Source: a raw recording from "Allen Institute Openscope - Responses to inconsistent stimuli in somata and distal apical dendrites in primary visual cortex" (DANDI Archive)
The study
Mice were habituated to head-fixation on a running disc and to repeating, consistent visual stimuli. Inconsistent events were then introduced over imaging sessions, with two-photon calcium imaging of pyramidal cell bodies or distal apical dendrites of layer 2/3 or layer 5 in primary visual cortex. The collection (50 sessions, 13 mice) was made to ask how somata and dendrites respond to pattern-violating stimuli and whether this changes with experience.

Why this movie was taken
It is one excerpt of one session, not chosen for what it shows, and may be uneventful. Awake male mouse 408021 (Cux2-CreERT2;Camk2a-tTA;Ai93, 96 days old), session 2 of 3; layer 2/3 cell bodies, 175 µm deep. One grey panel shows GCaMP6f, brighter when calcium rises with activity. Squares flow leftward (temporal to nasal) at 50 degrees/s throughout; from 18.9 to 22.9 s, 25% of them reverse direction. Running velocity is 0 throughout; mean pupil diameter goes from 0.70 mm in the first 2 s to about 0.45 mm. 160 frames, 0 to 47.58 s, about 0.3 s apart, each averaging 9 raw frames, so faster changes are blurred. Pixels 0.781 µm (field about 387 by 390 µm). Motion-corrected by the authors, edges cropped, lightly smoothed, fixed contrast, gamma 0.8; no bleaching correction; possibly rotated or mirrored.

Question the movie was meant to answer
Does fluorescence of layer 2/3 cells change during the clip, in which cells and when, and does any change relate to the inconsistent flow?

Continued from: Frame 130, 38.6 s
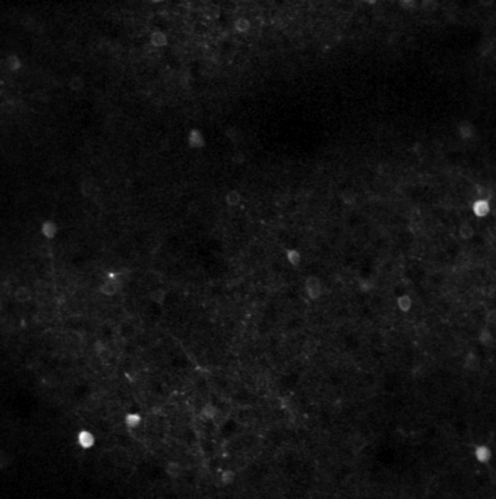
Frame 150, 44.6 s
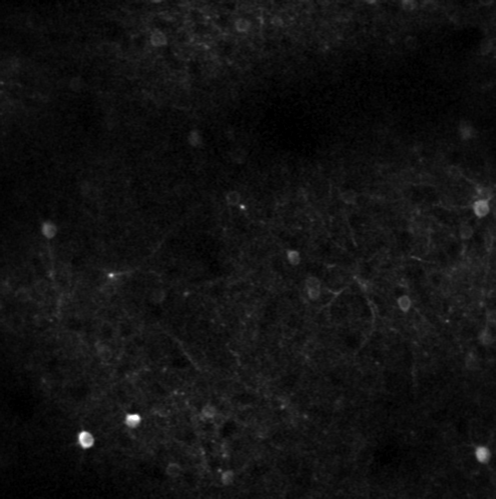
Layer 2/3 neurons pass through a lull of several seconds, then join another grouped bout by 44.6 s, almost 22 s after consistent flow returned. The outer paired neuron clears its large calcium load, falling by nearly half between 38.6 and 39.5 s and dimming further, with no sign of renewed strong spiking through 43.7 s. The inner neuron decays too, apart from modest rises at 40.4 and 41.9 s. Both then brighten from 44.0 s and peak together at 44.3 s, so this pair can be recruited together.

Thin dendrites light beside the edge neuron at 44.6 s while its soma rises only slightly, suggesting few spikes or dendrites of another cell. Branching dendrites also light up around the neuron beside the elongated profile, the one that burst at 20.6 s, but its soma does not brighten and the branches differ from those of its burst, so they more likely belong to an out-of-plane cell.

The compact spot, gone by 39.5 s, flares again with its thin process while the ring-shaped soma beside it stays faint, weakening the earlier idea that it is that cell's dendrite. Dim rings elsewhere hold steady, so recurring shared drive or network state remains the likelier explanation.

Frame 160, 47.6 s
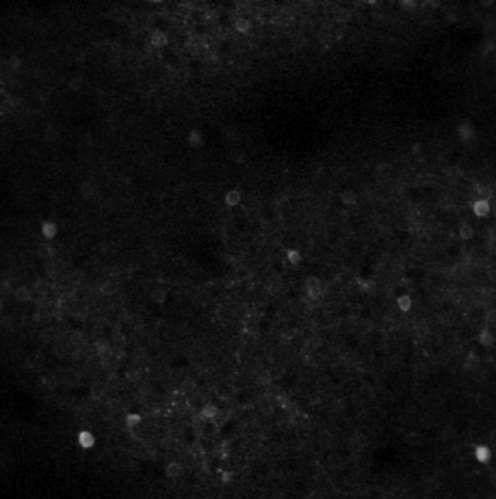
The last grouped bout breaks up within about 0.6 s, and layer 2/3 returns to sparse, staggered firing nearly 25 s after consistent flow returned. By 45.2 s the dendrites around the neuron beside the elongated profile are gone, and the compact spot has nearly vanished. The inner paired neuron loses calcium quickly to 45.8 s and rises modestly at 46.4 and 47.0 s as a process and beaded spots light beside it. Its outer neighbour also dims, rises again briefly at 45.5 s, then clears slowly.

A ring-shaped soma near the isolated neuron rises at 45.5 s, peaks at 45.8 s at about five times its resting level and fades by 46.7 s. The ring-shaped neuron below the vessel shadow brightens slightly at 47.6 s, after the spot beside it disappeared by 46.1 s, so that spot probably belongs to another cell.

Many cells changed throughout the clip. A few small somata were most active during the reversal, but grouped firing of the same kind came before and after it. Ongoing drive or network state explains most of the activity more simply, though one reversal can neither exclude nor establish mismatch responses in those few cells.

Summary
Layer 2/3 pyramidal neurons combine feedforward visual, feedback and local inhibitory input. Spikes admit calcium that brightens GCaMP6f until the calcium is cleared. Here a sparse subset fired in brief, staggered bouts throughout while most labelled somata stayed dim rings. Under consistent flow, the edge neuron burst at 2.7, 4.8 and 9.6 s, the central neuron (upper half of the elongated profile) at 1.8, 6.9 and 14.7 s, the isolated neuron at 16.2 s and the far-side neuron at 16.8 s. Somata and dendrites usually lit together, probably through backpropagating spikes, and thin dendrites dimmed first. Grouped bouts appeared at 9.6 and 15.9 s, before any violation.

The edge neuron burst again at 18.6 s, just before the reversal. During it, two small somata rose by 19.5 s, a cluster built up at 20.3–20.9 s, and the edge neuron burst again at 20.9–21.2 s. After restoration at 22.9 s, groups with changing members recurred at 26.3, 34.1, 36.8–37.4 and 44.3–44.6 s. Sparse firing continued to 47.6 s.

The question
The movie answers partly. Fluorescence clearly changes, most strongly in the edge, isolated and paired lower neurons, and more briefly in the central, far-side and vessel-margin neurons. A link to inconsistent flow is not shown. No population response follows 18.9 s, and background fluorescence during the reversal equals that before it. The best candidates are single cells: the neuron beside the elongated profile, whose only burst came at 20.6 s; a faint soma near the centre active at 20.9 s; the soma beside the edge cell at 19.5 s; and a ring-shaped soma across the vessel shadow, raised about threefold from 19.5 to about 22.5 s, though it also fired at 31.7 s. Similar groups preceded and followed the reversal, and none of these somata brightened during a reversal in another excerpt of the same field four days later. No cluster marks restoration. One reversal cannot exclude small or direction-selective responses. In other work, V1 responses to stopped flow were larger in running than in still mice [PMC8655498], and this mouse was still.

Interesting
1. The paired lower neurons switch between separate firing (9.6 s), firing half a second apart (36.8–37.4 s) and rising together (44.3 s). This could reflect partly shared input gated by network state, but their frame-to-frame changes correlate only weakly (about 0.14, little above chance). Whole-session correlations, with and without stimuli, and paired recordings would test shared drive and connection.

2. The most active somata look filled, whereas most others are rings with dark nuclei. Some filling is only high calcium masking the nucleus: at their dimmest, the edge and outer paired somata show a darker core. The isolated soma and the filled soma near the lower border of the field do not. The latter stays bright and steady throughout (variation about 3%), yet it fired strongly in an excerpt from the previous day, so it is quiet here rather than unresponsive. Nucleus-filled neurons respond abnormally after long expression in other work [PMC9699699]. Nuclear staining would help.

3. Grouped bouts recur with changing members while the mouse is still and its pupil smaller than at the start; somatic onsets cluster more than expected by chance. Background fluorescence also fell by about 15–20% over the first 6 s as the pupil narrowed, though bleaching could contribute. Bouts could be quiet-state network events or visual drive; confidence is low. Epileptiform events occurred in 1 of 7 mice of this genotype elsewhere [PMC5604087], but no flash spanning the field appears here. Aligning bouts to pupil traces and LFP, under grey screen and during flow, would separate these.

